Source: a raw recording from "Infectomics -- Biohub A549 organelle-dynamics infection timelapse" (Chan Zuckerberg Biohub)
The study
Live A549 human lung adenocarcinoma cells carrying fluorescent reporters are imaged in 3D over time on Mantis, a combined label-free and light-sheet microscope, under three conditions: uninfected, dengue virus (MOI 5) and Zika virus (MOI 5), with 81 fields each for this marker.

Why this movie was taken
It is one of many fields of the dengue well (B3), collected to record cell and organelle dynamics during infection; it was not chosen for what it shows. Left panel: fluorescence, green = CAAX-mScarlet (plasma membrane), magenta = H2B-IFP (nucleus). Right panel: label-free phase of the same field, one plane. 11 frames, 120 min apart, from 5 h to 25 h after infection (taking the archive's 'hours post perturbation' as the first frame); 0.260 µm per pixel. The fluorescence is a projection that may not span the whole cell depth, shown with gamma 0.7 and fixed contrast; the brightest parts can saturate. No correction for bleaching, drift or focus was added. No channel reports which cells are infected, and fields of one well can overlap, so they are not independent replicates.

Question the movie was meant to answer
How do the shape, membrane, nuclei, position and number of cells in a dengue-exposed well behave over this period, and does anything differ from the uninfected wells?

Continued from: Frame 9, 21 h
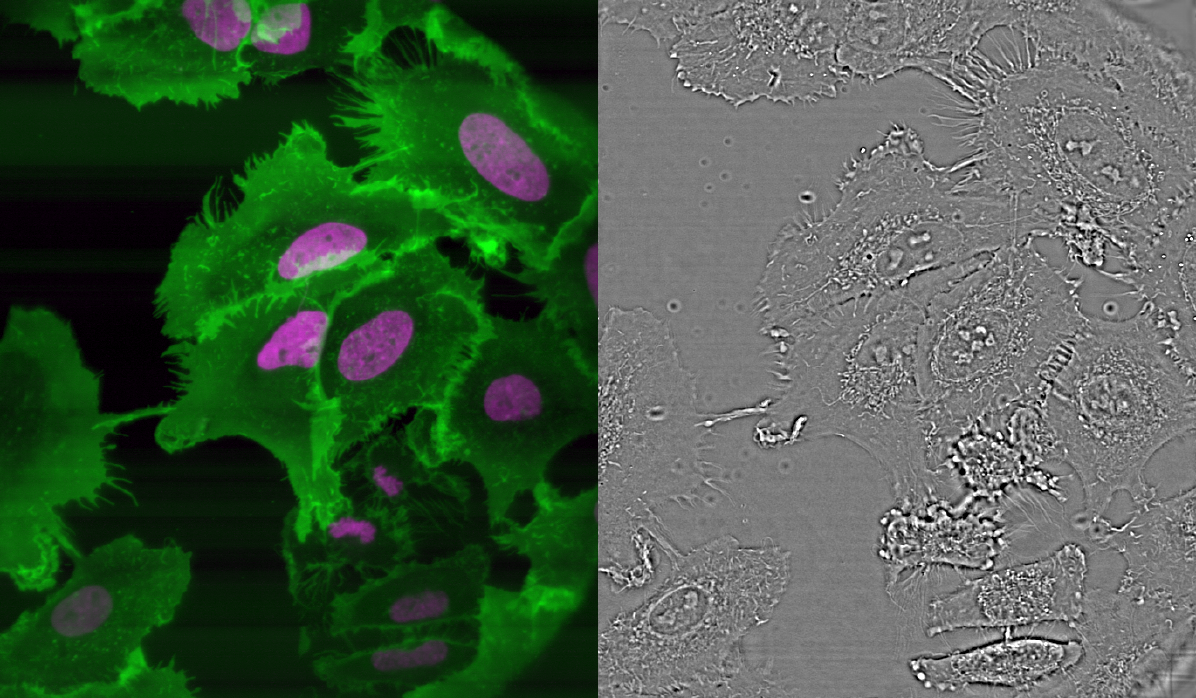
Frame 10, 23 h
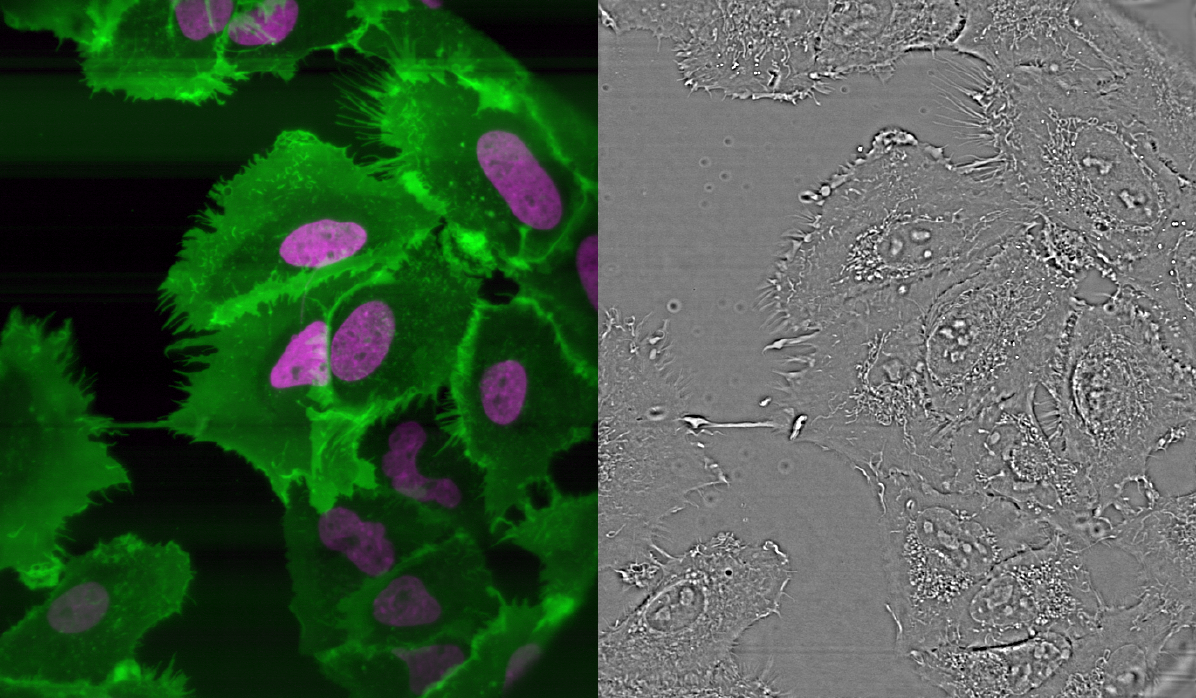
The four new daughters are completing their return to interphase, confirming both divisions. The upper pair's compact H2B bars have expanded into larger, paler nuclei, still bent and lobed, while the lower pair's have broadened further. Phase shows the crumpled, blebby margins gone: these cells have reattached, flattened and closed much of the space around them, and the bridge-like contrast between the lower pair is less distinct. The lobing probably reflects recent nuclear reassembly or crowding; because the upper pair's mother already had a two-bodied nucleus, an inherited chromosome abnormality could also contribute, and nothing points to viral damage.

The older daughters' thread has lengthened to about 15 µm and crosses their CAAX-rich seam in the H2B channel, strengthening the chromatin-bridge reading. It can be followed from the upper nucleus to the tip of the lower one, so it appears unbroken. The lower nucleus is pressed into a wedge along the central cell's border, with its point drawn toward the thread, perhaps by tension.

Both older daughters have broad, spiky free margins, and the newcomer's tether is straighter, probably under tension. I see no death, so cytopathic effect remains unapparent at 23 h.

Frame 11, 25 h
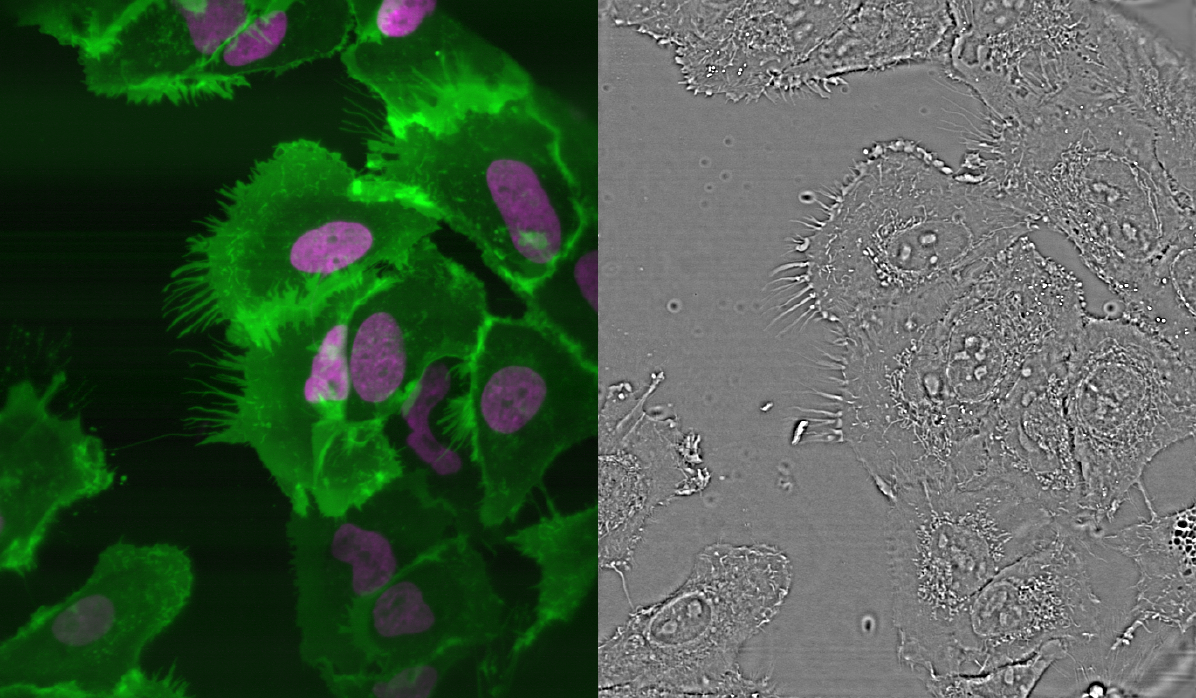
The older daughters are withdrawing from the open space. Their broad free margins have pulled inward, most strongly in the lower cell, leaving long parallel retraction fibres anchored to the former footprint. The newcomer has shrunk back too, and the stout tether has thinned to a single faint CAAX fibre, which still runs from its margin to the lower daughter's fibres.

The upper daughter has meanwhile rebuilt a broad CAAX-rich overlap with its large neighbour, while a slit has opened between that neighbour and the central cell. Another cell has advanced from above, bringing its nucleus into view and overlapping the same neighbour's upper edge. The lower daughter's nucleus is squeezed narrower against the central cell. The H2B thread between the sister nuclei survives, fainter and bowed, now about 20 µm long; at least 16 h after division it outlasts the roughly 10 h median reported for induced bridges, which seldom break unless stretched well beyond this length [PMC7347108].

The recent daughters' nuclei remain bent, one now crescent-shaped, so crowding or organelle pressure probably contributes alongside recent reassembly. A partly visible cell at the lower right contains clustered vacuole- or droplet-like bodies, possibly stress but not specific to dengue.

By 25 h, this field shows three probable divisions and no clear death; attributing any behaviour to dengue requires the uninfected wells.

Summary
A549 cells hold one another loosely and crawl by pushing actin-driven protrusions from margins they can also retract. From 5 h to 25 h these cells kept all of that activity, with CAAX-mScarlet marking their ruffles, seams and retraction fibres. The large marginal cell very probably divided between 7 h and 9 h. Its daughters had decondensed their chromatin and spread by 11 h, then sent out short-lived arms, but a thin H2B strand, probably a chromatin bridge, linked their nuclei from 11 h and was still there at 25 h. The lower daughter built a broad contact with an incoming cell by 15 h; that contact was loosening by 17 h, was a tether at 21 h and only a faint fibre at 25 h. Two adjoining lower cells, one with a two-bodied nucleus, very probably divided between 19 h and 21 h, and their four daughters had mostly respread by 23 h. Several older nuclei dented and recovered, probably under mechanical load. By 25 h the older daughters were withdrawing from open space, leaving fibres behind. No cell clearly died.

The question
This movie answers the question partly. It describes behaviour in a dengue-exposed well: cells stayed adherent, kept remodelling membrane and contacts (11, 15 and 21 h), moved modestly, and gained three cells through three probable divisions (9 h and 21 h). Other cells crossed the field's edges, so a simple count is not proliferation. Nuclear shape changed often, and I saw no clear death or widespread cytopathic effect through 25 h. Three uninfected fields viewed for comparison also show dividing cells, ruffled margins and lobed nuclei, and one has a long-lasting H2B strand, so none of these is evidence of dengue. In another field of the same dengue well one cell rounds up with clumped H2B at 21 h and probably dies, so absence of death here does not describe the well. Rates cannot be compared, because infection is unmarked and each field holds few cells. Granules, vacuole-like bodies and late withdrawal are not specific to dengue.

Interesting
1. The older sister nuclei stayed linked by a faint H2B strand from 11 h to 25 h, at least 16 h after their division. It grew from about 4 to 20 µm as they separated and had no matching CAAX line; at 15–17 h only a stub was visible. It is probably a persistent chromatin bridge from a segregation error. In other cells such bridges last a median of about 10 h, and break by actomyosin force after being stretched [PMC7347108], so the short span here may have spared it. Confidence is high for the strand, moderate to high for the bridge. Inspecting the 3D stack, and staining lamin and BAF, would test it.

2. Two adjoining cells divided within the same two-hour interval, and some daughters kept bent nuclei at 25 h. The pair may be sisters with shared cycle timing, and one mother's two-bodied nucleus may have favoured lobed daughters. Confidence is high for the divisions, low for kinship and inheritance; chance is possible. Lineage tracking with a FUCCI reporter across infected and control wells would test timing, and lamin imaging the bent shape.

3. A broad contact lasted only hours before both partners withdrew (15–25 h), down to one fibre. This may reflect contact inhibition of locomotion or weak junctions. Confidence is high for withdrawal, low for mechanism. E-cadherin imaging, Rac or Rho inhibition, and contact-lifetime measurements with an infection marker would help separate these.

